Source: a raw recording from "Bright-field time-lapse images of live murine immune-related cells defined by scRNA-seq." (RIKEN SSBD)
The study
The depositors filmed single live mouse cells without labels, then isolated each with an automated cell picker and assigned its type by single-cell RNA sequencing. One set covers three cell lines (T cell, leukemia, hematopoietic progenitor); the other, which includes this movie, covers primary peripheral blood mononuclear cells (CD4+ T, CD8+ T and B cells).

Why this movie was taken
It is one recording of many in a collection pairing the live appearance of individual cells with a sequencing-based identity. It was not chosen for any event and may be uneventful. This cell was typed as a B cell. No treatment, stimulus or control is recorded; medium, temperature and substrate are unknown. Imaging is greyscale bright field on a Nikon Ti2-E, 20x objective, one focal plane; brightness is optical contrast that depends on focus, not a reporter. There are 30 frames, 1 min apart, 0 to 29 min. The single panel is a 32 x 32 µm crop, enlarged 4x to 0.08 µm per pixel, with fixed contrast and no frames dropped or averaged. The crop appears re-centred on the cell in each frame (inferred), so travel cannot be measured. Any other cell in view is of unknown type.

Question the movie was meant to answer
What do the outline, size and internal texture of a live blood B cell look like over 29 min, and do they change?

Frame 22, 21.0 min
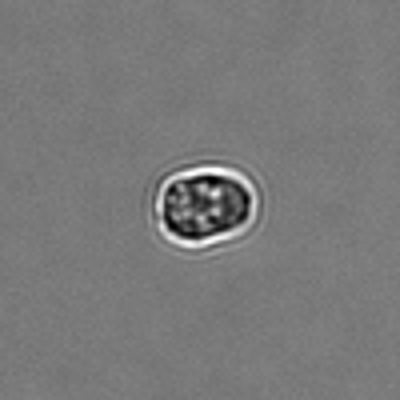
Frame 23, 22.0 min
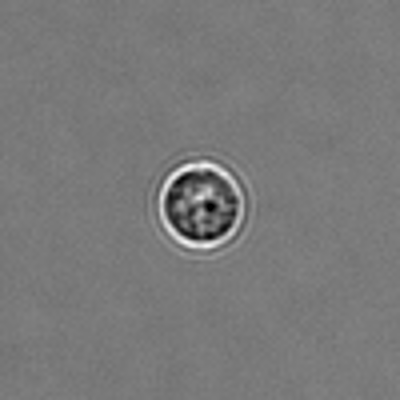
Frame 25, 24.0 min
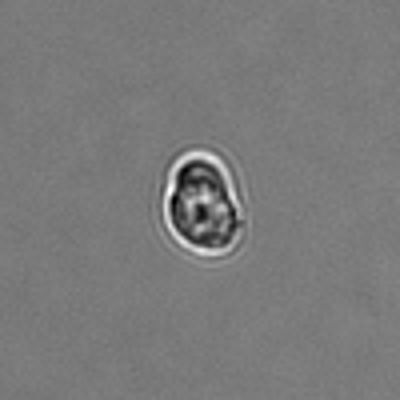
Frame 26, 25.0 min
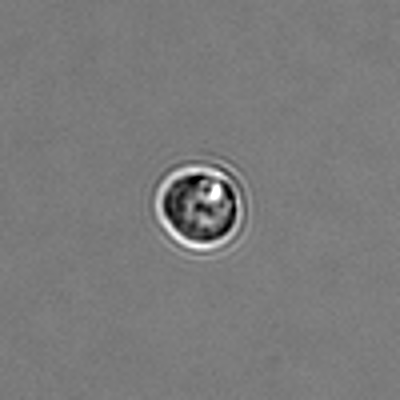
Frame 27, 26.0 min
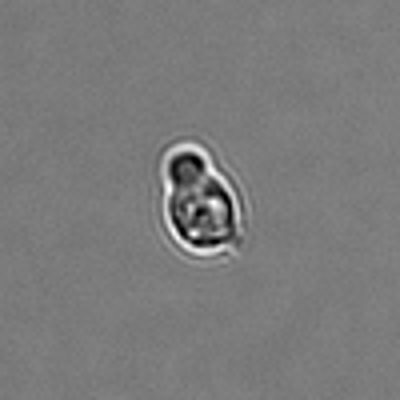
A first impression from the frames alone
Abrupt switch from a quiet sphere to repeated, reversible deformation. Seen: the cell is close to circular, about 6 to 7 µm across, through 20 min. It is then elongated or lobed at 21, 24, 26, 27 and 29 min, and round or nearly round at 22, 23, 25 and 28 min. No stimulus is recorded. Inference: the cortex crossed a threshold, with first firm contact or adhesion, accumulated light or handling stress, or early apoptosis as candidate triggers. The outline stays continuous with no fragments or obvious shrinkage, which favours a reversible cortical process, but 9 min is too short to exclude early death.

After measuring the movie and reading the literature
Round B cell begins reversible shape changes
A blood B cell that looked like a ball for 20 minutes was stretched or lobed in 6 of the next 9 frames and rounded up in between; the other three B cells opened also deform and recover, but none shows the same late start.

What cannot be tested comes first: there is no viability, calcium or cortex marker and no light or substrate control, so cause and mechanism stay open.

The shape change is seen. For 20 min this B cell shows a near-circular outline about 5.8 um across. It is then elongated or lobed in 6 of the last 9 frames, with aspect ratio up to 1.70, and round in the other three. A halo-based outline gives the same split at low threshold. At a higher threshold the first event (1.20) overlaps a dim earlier frame (1.21); the five later ones do not. Estimated volume stays nearly constant and the short axis falls as the long axis grows, so this is deformation, not an elongated cell seen end-on.

'Quiet' needs correction. A small knob appears at 11 min and a dark crescent at 19 min. The re-centred crop also hides travel. Background texture, checked against a debris particle, gives about 8 um/min before onset and 9 um/min after it. Travel slowed at 20-21 min as the halo brightened, but an equally slow spell in the first two minutes led to no clear elongation. The long axis followed travel within 15 degrees in 6 of 6 deformed frames, but that is only two headings. Moving cells in the other movies head roughly the same way, so travel may be passive drift.

Three of three other B cells opened deform and recover: one throughout, one in a single clear frame, one early before becoming round. None repeats the late onset, and the last reverses the order. One CD8+ T cell is polarised nearly throughout. I claim nothing beyond these four B cells.

Could the recording have produced it? The 4x enlargement, fixed contrast and crop re-centring cannot make lobes or bend an outline. A single focal plane and 1-min sampling could hide earlier or out-of-plane protrusions, and the halo jump at onset shows that focus, height or cell optics changed. So the deformation is real, while its exact onset is less secure.

I favour ordinary intermittent lymphocyte protrusion (about 65%), with tethering under drift as the best rival and early death not excluded. The cortical threshold is borrowed from other systems. The nearest paper opened reports spontaneous polarisation in cultured human CLL cells; B-lymphoma lines also show protrusive oscillation. What remains new is one minute-scale record in a primary mouse B cell. The record reports no such event, and the probable source paper could not be opened (named).

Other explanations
1. Contact or tethering under drift (about 18%). For: travel slowed to 2.9 um/min at onset, the halo changed, later long axes follow the heading. Against: the cell also moved at 1.9-2.6 um/min in the first two steps with no clear elongation following, so only 1 of 2 slow spells goes with deformation; it was back at 9-10 um/min while deforming; AR and speed are not negatively related (Spearman +0.34, p = 0.07). No substrate test possible.
2. Stress, light or early death (about 12%). For: blebs occur in dying cells and light accumulates. Against: volume steady, the cell re-rounds, and plate3_35 becomes calmer with time. Later sequencing is only indirect evidence of viability. Nine minutes cannot exclude it.
3. Rigid elongated cell seen end-on (under 3%). Round frames would then show the short axis, 4.8-5.3 um; they show about 5.4-5.8 um.
4. Focus or segmentation artefact as the whole effect (under 2%). Lobes are visible by eye; plate4_89 has halo about 90 with a round outline, and plate3_35 brightens as it rounds. A partial effect on apparent onset is not excluded: out-of-plane protrusions could be missed in dim frames 15-20.

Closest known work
Nearest: PMC7010256 (opened). 10-38% of cultured primary human CLL cells (malignant B lineage) spontaneously adopt a polarised shape, and polarised cells move faster. Same: round and polar shapes without stimulus in B-lineage cells. Differs: malignant, human, after 48 h culture, scored as fractions. What is left as new: one minute-by-minute record of onset and re-rounding in a primary mouse blood B cell; no new mechanism.
- PMC9763939 (opened): B leukaemia/lymphoma lines under confinement polarise with uropods; MCL lines show dynamic protrusions while oscillating on one spot. Differs: lines, confinement.
- PMC4328143 (opened): stochastic, reversible switch to polarised bleb motility above a contractility threshold, also in suspension. Differs: zebrafish progenitors, a stable polarised state, induced by LPA or confinement.
- PMC3880260 (opened): long time-lapse of B lymphocytes with contours; cells fated to die tend to move faster. Passages read report no minute-scale reversible lobes.
- PMC9627044 (abstract only): CXCR5-dependent B-cell migration.

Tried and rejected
- Variance-mask outline: frames 2 and 3 contaminated by debris; replaced by an edge tracker and an eroded mask.
- Edge tracker on low-contrast frames, plate3_70 and CD4+: visibly wrong in places, so those AR values are not used; visual inspection instead. The halo outline in plate4_89 gives only AR 1.09 at frame 7, so it under-reports small protrusions.
- One combined script gave no output; it was split.
- Interior-texture correlation with rotation: lag-1 0.50 against lag-10 0.48 in this movie and similarly small differences in the others, so it cannot test rolling.
- Background tracking in the CD8+ movie failed in many steps; plate4_89 was stationary.
- Axial clustering of long axes: R = 0.91, p about 0.015 for frames 25, 27-30, but p about 0.11 with frame 22 included.
- Halo asymmetry against heading: opposite in this movie, but the sign varies between movies; not interpreted.

